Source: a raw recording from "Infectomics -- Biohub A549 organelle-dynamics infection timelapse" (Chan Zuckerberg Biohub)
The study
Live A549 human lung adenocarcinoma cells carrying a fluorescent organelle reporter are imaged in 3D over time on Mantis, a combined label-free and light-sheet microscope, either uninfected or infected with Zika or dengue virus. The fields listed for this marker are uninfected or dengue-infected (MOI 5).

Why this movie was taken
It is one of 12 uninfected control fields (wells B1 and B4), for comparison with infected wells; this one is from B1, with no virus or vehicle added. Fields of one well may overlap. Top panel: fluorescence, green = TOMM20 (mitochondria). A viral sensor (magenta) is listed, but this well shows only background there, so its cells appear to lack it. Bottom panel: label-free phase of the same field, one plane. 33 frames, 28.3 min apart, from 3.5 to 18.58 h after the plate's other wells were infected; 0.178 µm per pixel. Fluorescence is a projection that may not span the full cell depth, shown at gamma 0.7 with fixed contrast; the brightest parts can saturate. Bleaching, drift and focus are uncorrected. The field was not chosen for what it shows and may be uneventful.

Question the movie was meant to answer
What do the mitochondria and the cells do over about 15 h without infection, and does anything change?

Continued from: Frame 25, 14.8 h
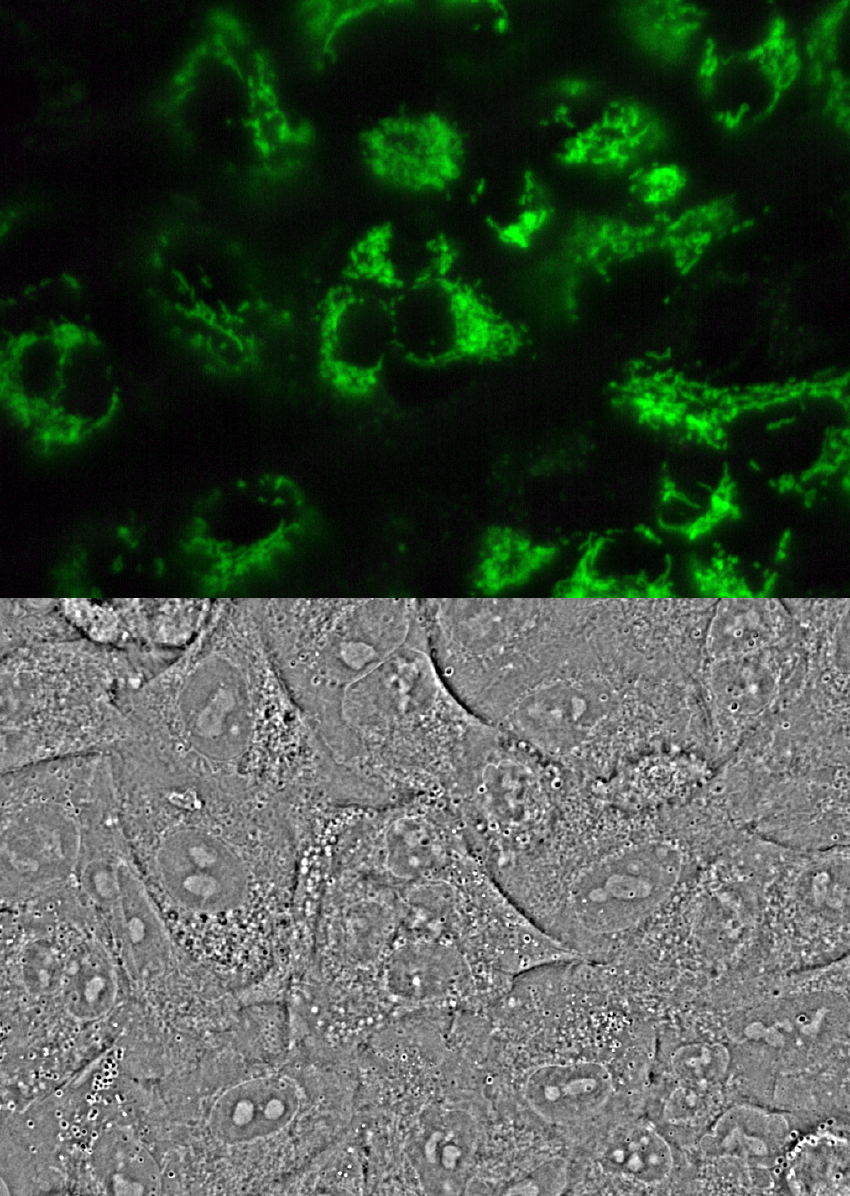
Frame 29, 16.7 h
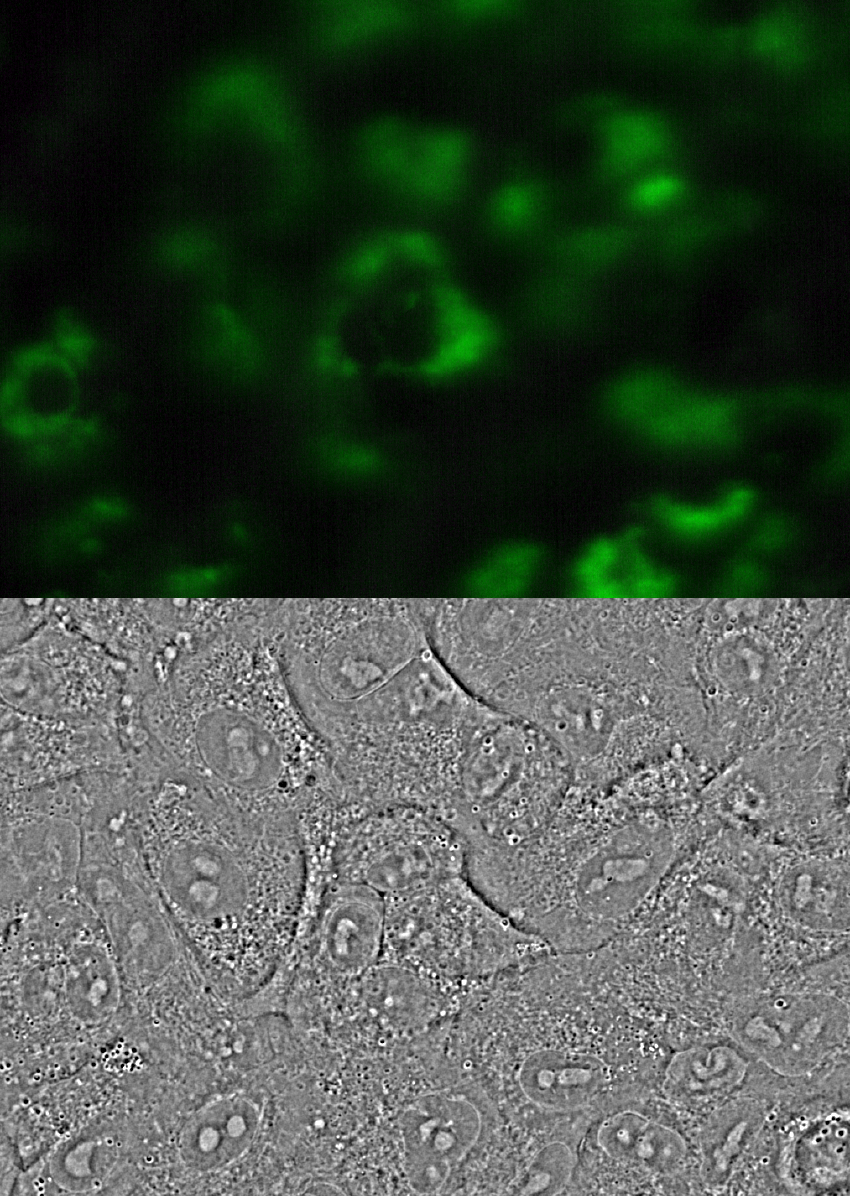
The sheet is largely settling back into interphase. The rounded cell at the upper edge flattens by 15.3 h, which fits the end of the suspected division, although the field still cuts off its daughters. The outer pair's small partner lowers and spreads its granular body from 15.8 h. This renewed adhesion argues against rapid disintegration, but a nucleus is still not visible.

In the central cluster, the left daughter's two mitochondrial patches join by 16.2 h into an arc over its nucleus, while its sister keeps one compact patch. The two older cells below differ: one spreads its mitochondria into a long, looser arc, and the other keeps a dense mass at its tapered end. Microtubule transport within changing cell shapes probably drives these rearrangements.

Near the lower edge, the looped threads of one new daughter gather by 15.3 h into a lasting crescent beside a single, indented nucleus; its sister's nucleus lies next to it. Both daughters thus return to perinuclear clustering within about an hour and a half of cleavage.

The raised cell at the lower corner stays round and shows no chromosomes. The uniform TOMM20 blur at 16.7 h is defocus, not mitochondrial swelling.

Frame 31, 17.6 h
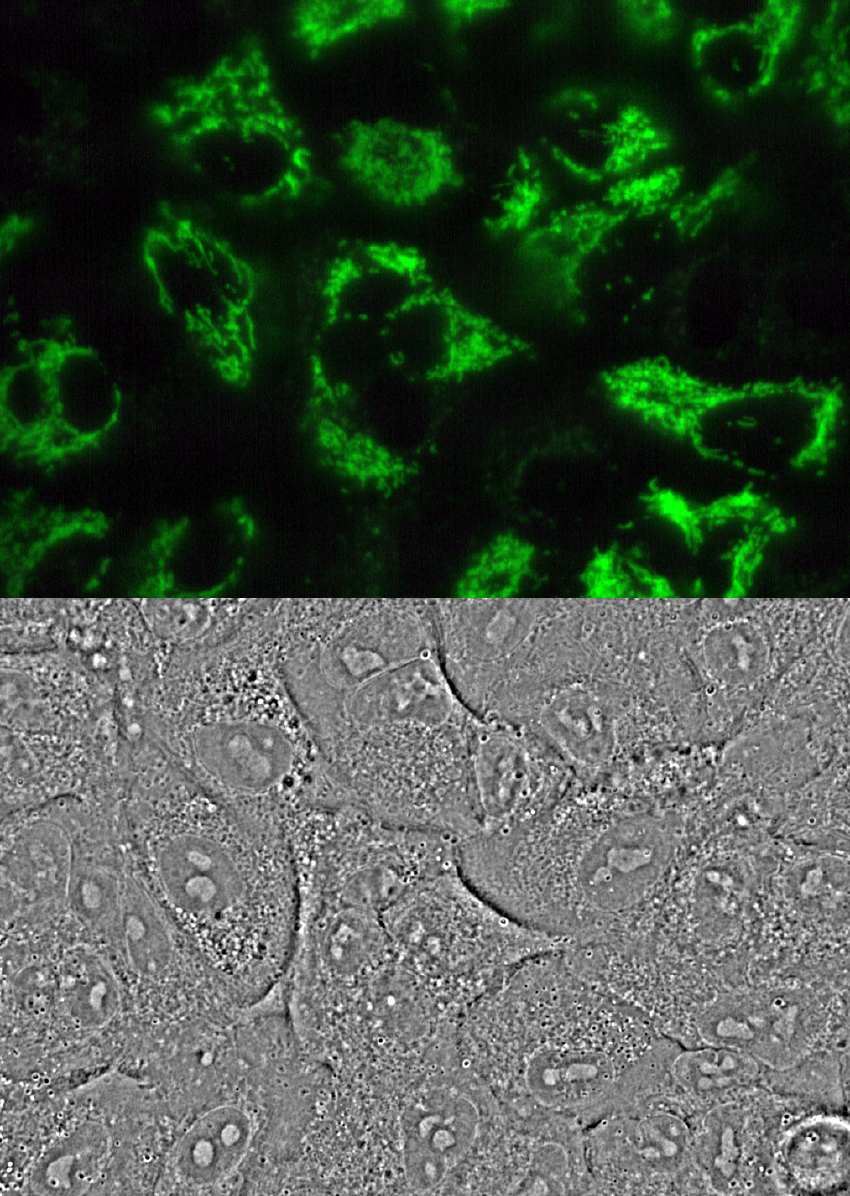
The cells are mostly in interphase, and their mitochondria keep changing layout. Rods, threads and long tubules reappear by 17.2 h, confirming that the 16.7 h blur was defocus. In the cell near the outer edge, the dense patch beside the nucleus sends a thin strand along the nuclear underside by 17.6 h, partly enclosing it; microtubule transport is likely, though a change in imaged depth could contribute. In the upper-left cell, mitochondria and dark granules lie together above a now more horizontal nucleus, suggesting shared positioning or nuclear rotation.

The central cluster's upper cell loses its rounded margin and blends into its neighbours, probably by respreading, while mitochondria still pack its neighbour's tapered end. A cell above narrows and its nucleus looks squeezed, probably by tension or crowding from neighbours.

The lower-corner cell remains round and bright-rimmed, as it has since about 12.5 h, and shows neither chromosomes nor clear TOMM20 signal. Five hours without cleavage is far longer than the divisions seen here, so poor attachment or retraction is likelier than a normal mitosis.

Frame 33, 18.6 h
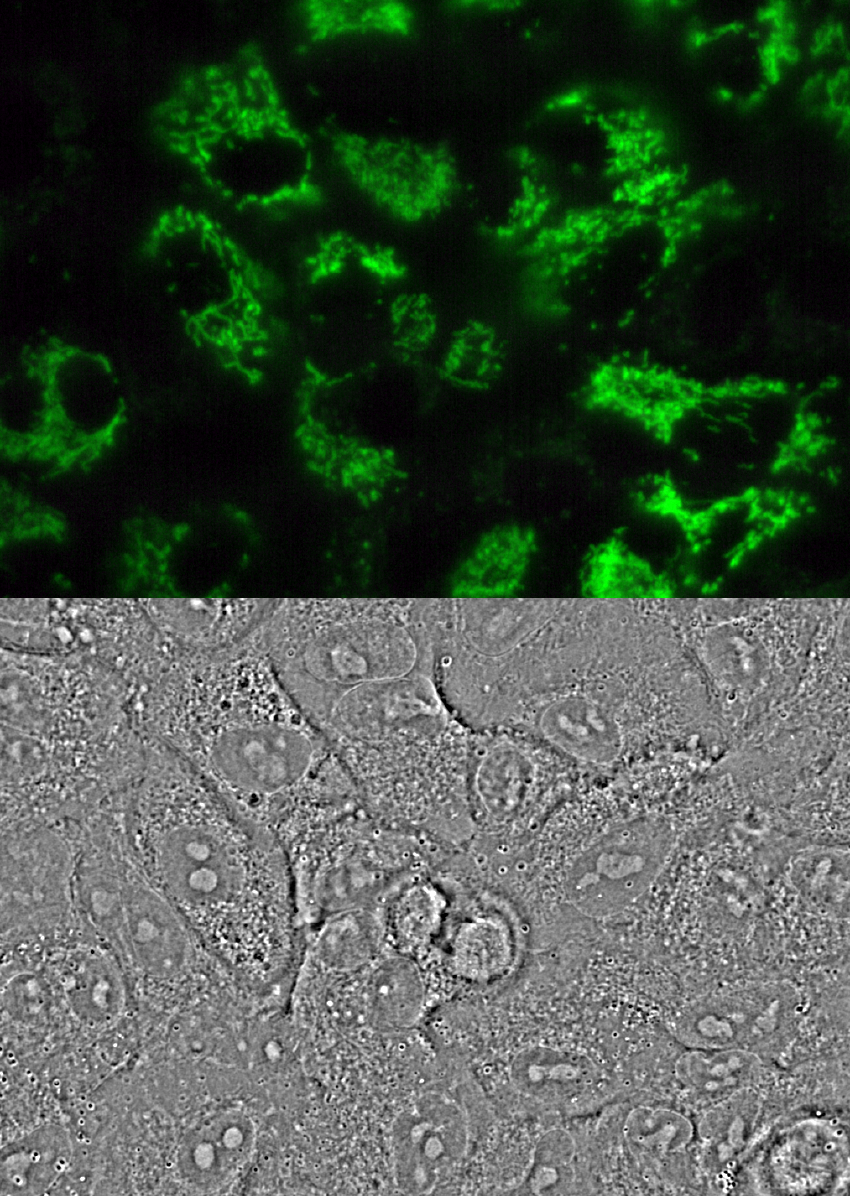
A cell in the central cluster, the one with mitochondria packed into its tapered end, has very probably divided. Its margins thicken at 18.1 h while its tail is still attached and its mitochondria spread out. By 18.6 h the tail is gone and two rounded, touching bodies have replaced it, each with its own TOMM20-labelled rods and short threads. Rounding and cleavage therefore fit within about half an hour; metaphase was not captured. As in the earlier divisions, the mitochondria disperse before being shared, probably by CDK1-driven fission, though some remain thread-like.

In the cell near the outer edge, the strand under the nucleus breaks up by 18.1 h, and separate threads lie across the nuclear region by 18.6 h. The partial ring was transient. The lower-corner cell broadens but shows no division, so retraction remains possible.

Across 15 h, virus-free cells remodel mitochondria repeatedly through movement and division, with no lasting, sheet-wide fragmentation or collapse.

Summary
These virus-free A549 cells keep a crowded sheet continuous by spreading, contracting, respreading and dividing, while mitochondria follow the changing cell layout. TOMM20 marks mitochondrial position and shape, not function. At 3.5 h, most labelled mitochondria form perinuclear crescents or patches, and a lamella seals the one open gap by 6.8 h. Three upper-sheet cells round between 7.3 and 8.2 h and cleave by about 8.7 h. Their mitochondria become short rods spread through the cell, reach both products, and cluster again as the cells flatten, probably through Drp1-dependent fission and microtubule transport. Two of these divisions give normal-looking pairs; the outer one apparently leaves a binucleate cell beside a small blebbed body with mitochondria but no visible nucleus. A lower-edge cell very probably divides between 13.4 and 14.3 h with little visible rounding, and its mitochondria loop around both new nuclei. A division at the upper edge around 14.8 h is likely but cut off. The compact cell present from the start flattens by 10.6 h without dividing, and a lower-corner cell stays round from 12.5 h. By 18.6 h, a central cell has very probably divided, while interphase cells keep rods, threads and arcs.

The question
This movie answers the question partly. Without infection, the cells close a gap, change shape and divide, and their mitochondria rearrange within half an hour. The main organelle change is local and tied to division: rings or crescents become dispersed short rods, then cluster again (7.3 to 11.5 h). It is milder in the lower-edge division, where threads persist or re-form by 13.9 h, and in the last one (18.1 to 18.6 h). From 3.5 to 18.6 h there is no lasting, sheet-wide fragmentation or collapse: typical connected mitochondrial length stays level, although the same measure falls by more than half in the first rounded cells. No death is confirmed. The blur at 5.4, 12.0 and 16.7 h is defocus, since threads return afterward. An uninfected field can therefore contain fragmented mitochondria, binucleate cells and blebbed bodies, none of which should be credited to virus by itself. Limited depth, uncorrected focus and bleaching, and one small field prevent reliable measurement of TOMM20 amount, mitochondrial mass or division rate; function is not reported.

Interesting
1. The outer division (by 8.2 h) separates mitochondria but apparently not nuclei: from 9.6 h the larger body holds two nuclei, while the small blebbed one shows none and lowers only from 15.8 h. A furrow displaced by uneven cortical contraction, or a spindle set off-centre, could explain it. The two nuclei are clear; the small body's lack of a nucleus and its viability are less certain, because blebs and the single phase plane could hide one. DNA, myosin and caspase reporters with longer tracking would test this.

2. Three nearby cells round within about an hour (7.3 to 8.2 h), and a fourth domes up at the lower edge at 7.7 h. They may be related cells with similar cycle timing, or mechanically triggered by gap closure and stretching; chance is quite possible with so few events. Lineage tracking with a FUCCI cell-cycle reporter across many fields, plus controlled stretch, would separate these.

3. Mitochondrial fragmentation differs between divisions: short rods in the rounded cells at 7.7 h, but long threads around the new nuclei by 13.9 to 14.3 h in the flatter lower-edge cell. Fragmentation may scale with rounding, or the rods may have re-fused between frames. The difference is clear, its cause speculative. Imaging every minute with a Drp1 reporter would decide.

